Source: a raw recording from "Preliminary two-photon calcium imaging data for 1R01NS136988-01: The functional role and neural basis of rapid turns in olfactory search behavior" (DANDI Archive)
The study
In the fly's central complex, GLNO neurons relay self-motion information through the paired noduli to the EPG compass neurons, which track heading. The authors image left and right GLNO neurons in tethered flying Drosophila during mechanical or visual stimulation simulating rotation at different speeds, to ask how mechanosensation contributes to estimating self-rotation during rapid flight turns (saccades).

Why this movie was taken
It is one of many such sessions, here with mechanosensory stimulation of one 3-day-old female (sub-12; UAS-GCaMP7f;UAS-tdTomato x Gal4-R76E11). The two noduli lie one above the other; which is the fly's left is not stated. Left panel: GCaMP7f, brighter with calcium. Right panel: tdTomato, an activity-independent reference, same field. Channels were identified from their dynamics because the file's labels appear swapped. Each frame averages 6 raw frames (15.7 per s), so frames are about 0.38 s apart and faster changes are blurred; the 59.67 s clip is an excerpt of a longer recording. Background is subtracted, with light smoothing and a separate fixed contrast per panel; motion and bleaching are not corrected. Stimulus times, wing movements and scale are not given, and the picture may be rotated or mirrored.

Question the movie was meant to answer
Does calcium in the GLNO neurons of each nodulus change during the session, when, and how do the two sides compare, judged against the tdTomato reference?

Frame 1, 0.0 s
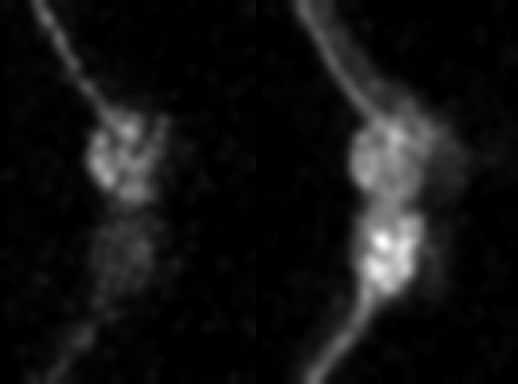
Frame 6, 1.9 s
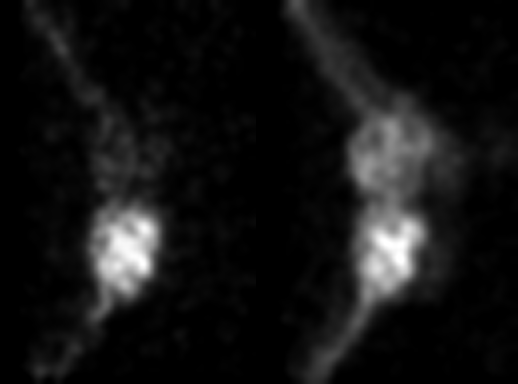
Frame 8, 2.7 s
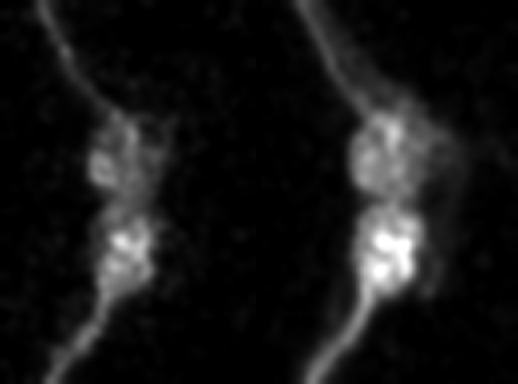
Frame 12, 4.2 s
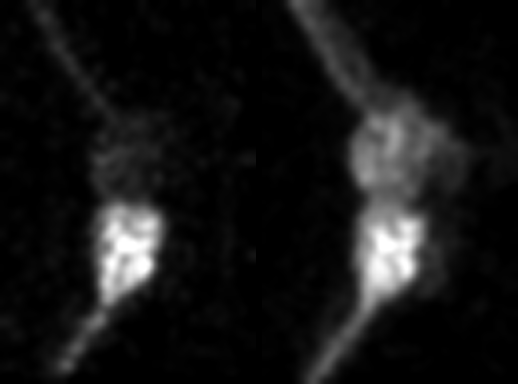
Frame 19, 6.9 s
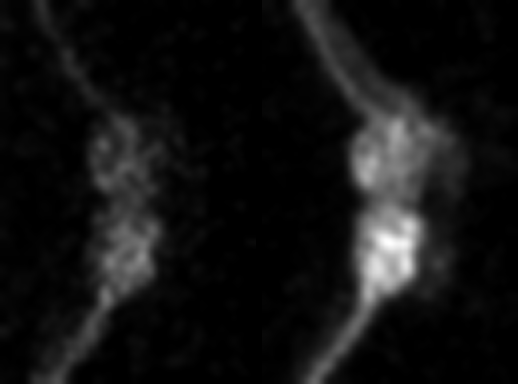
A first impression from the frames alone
The two arbors may trade off along an L-shaped curve, with the losing side held at a floor, rather than mirroring each other. The arbors usually move in opposite directions, but not symmetrically. The upper arbor stays near its floor through large changes in the lower one (about 37.5-40.5 s and 49.0-50.5 s). It reappears only once the lower has lost most of its signal (12.6, 20.3, 30.2, 50.9, 58.5 s). The reverse case, with the lower at its floor while the upper wanes, occurs at 45.1-45.9 s. tdTomato is far steadier. Inference: a single signed turn signal plus a small resting level, cut off at zero on each side, would produce this 'late release' without hysteresis or inhibition that outlasts the peak. A PEN neuron reading one nodulus would then lose graded information about the non-preferred direction at high drive.

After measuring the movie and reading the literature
Turn-signal pair trades off in an L shape
In all six recordings (five flies), when fly-brain turn-signalling neurons on one side glow brightly those on the other usually sit near their dimmest level instead of mirroring the change, but the calcium sensor's own nonlinearity or a shared rise and fall of both sides could bend mirror-like signals into this shape.

GLNO neurons are thought to carry self-motion signals into the two noduli, where they contact the PEN cells that move the fly's compass (PMC9477501). The first reader proposed that the two sides trade off along an L, the loser held at a floor, and read this as one signed turn signal cut off at zero.

The needed test of that idea, activity against turn speed, cannot be run: stimulus times and wing strokes are absent.

The observation holds. The arbors' GCaMP/tdTomato ratios anticorrelate (rho -0.69) while their tdTomato signals do not. A line fits worse (RMS 0.175) than a sharp L (0.123), and the named moments check out. An L beats a line in 6 of 6 movies from five flies, although 1 of 6 is a blunt curve without a flat floor. Clipping, saturation, leak and frame averaging do not produce it. The floor is not empty: halves of a losing arbor still fluctuate together, from residual motion, sensor decay or real activity.

The interpretation is undecided. jGCaMP7f is steeply nonlinear, with a Hill coefficient of 3.1. Mirror-image signals raised to that power fit the main movie as well as a true L (difference 0.0001, interval -0.0008 to 0.0023). In 3 of 6 movies, from two flies, a sharper L fits better, but this advantage all but vanishes when frames with both sides dim are removed, and simulated mirror signals with a shared gain produce it falsely in 12 of 12 runs. So fluorescence shape alone cannot show that neurons are cut off, nor that PEN cells lose graded information.

Several measurements count against my simpler account. Simulated mirror signals with sensor bending give longer handover gaps (0.47-0.76 s) than seen (0.20 s), tighter scatter, and none of the main movie's rise/fall asymmetry on the upper side (-0.17); inverting the exponent does not straighten the relation. Shared gain with a linear sensor comes closer on the gap, so sensor bending is sufficient for the shape but not shown to be necessary.

'Late release' at half-height is shorter than one frame and appears in models without inhibition. The rise/fall asymmetry is not consistent between sides or movies, and the test failed its own simulated control, so lingering inhibition is unresolved. The predicted small resting overlap is absent in 5 of 6.

In walking flies P-EN signals in the noduli flip-flop with turns, with sigmoidal tuning centred on zero (PMC5440168). Opponency is therefore expected. What remains new is the L-shaped relation in flying GLNO fluorescence; its neural cause is untested. A relevant preprint remembered from outside these tools could not be searched.

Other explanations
1. Neural rectification of one signed variable with a small resting overlap (the reader's model). For: L in 6 of 6. Against: the overlap it predicts fits to about zero in 5 of 6 (only rec_16171166, c = 0.27), and non-rectified models give the same shape. Not excluded, 30%.
2. Exclusive left and right pulses with rests, no computed cut-off. For: simulated pulses give an L (line 0.241, L 0.085) and the gap nearest the main movie (0.149 vs 0.201 s). Against: both-low frames are rarer than simulated (5.7% vs 25.9% in main) and rarer than in circular shifts in 6 of 6. Stimulus times missing; 30% as a contributor.
3. Mutual inhibition with hysteresis. For: in the main movie, upper at mid-level lower is lower when lower falls than when it rises, -0.17 [-0.35, -0.02] with 0.35 s decay removed. Against: the other side shows 0.01 [-0.21, 0.23]; other movies range -0.29 to +0.11. The pooled mean is negative (-0.095, SEM 0.034 over 12 non-independent sides) and no simulation reproduced it, including those with inhibition (means -0.011 and 0.029), so the test failed its positive control and this is unresolved. 10%.
4. Late release. Seen: median 0.20 s in main, below one frame; 9 of 14 lower falls had an upper rise within 1.5 s; pooled median 0.20 s over 96 pairs, 71% positive. Models with no inhibition give equal or larger gaps, so it is not evidence for lingering inhibition.
5. Leak, clipping, averaging: rejected as causes. Motion and bleaching are small relative to GCaMP changes (tdTomato CV 0.07/0.09, loss about 10%). Saturation trims only the bright arm.

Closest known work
Nearest opened: PMC5440168 (Turner-Evans 2017). P-EN calcium in the paired noduli 'flip-flops' with turns in walking flies. Same: opposite left/right nodulus signals tied to rotation. Differs: P-EN, GCaMP6f, walking; spike tuning is sigmoidal, centred on 0 deg/s, each side encodes both directions and the total is roughly constant, which predicts a mirror relation before the sensor. What is left as new: the L-shaped left/right relation in GLNO fluorescence in flight, with its neural meaning untested.
PMC7793622 (Currier 2020; opened): LNa neurons projecting to the noduli are tuned to airflow direction, sign-inverted relative to P-FNs; a different input type, no left-against-right relation in the passages read.
PMC9477501 (Hulse 2021; opened): GLNO neurons (4 cells) input to PEN neurons in the noduli; mentions 'inhibitory LNO neurons'; connectome only.
PMC10060165 (jGCaMP8; opened): jGCaMP7f Hill coefficient 3.1.
PMC6283239 (nodulus neuron catalogue; seen in search, not opened).
From memory, not opened: a 2023 bioRxiv preprint from the Jayaraman lab on visuomotor competition building the rotational velocity estimate, probably including GLNO. Searches ran out first, so it may already show this relation.

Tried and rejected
Display clipping, saturation and leak as the source of the floor. Averaging as the source. Chamfered-L model: overlap about zero in 5 of 6. Sharper-than-sensor fit in 3 of 6 movies as evidence for rectification: withdrawn after a check. Hysteresis by rise/fall sorting at 0, 0.2, 0.35, 0.5 s decay: inconsistent, failed its positive control; a check's output was cut before rec_16171168's deconvolved rows, whose 0.35 s values come from a check. Inverse-power linearisation: not decisive, amplifies floor noise. Block-bootstrap intervals in a check held the fitted curves fixed, so they are somewhat too narrow. Literature searches found no GLNO recordings; checks were refused.

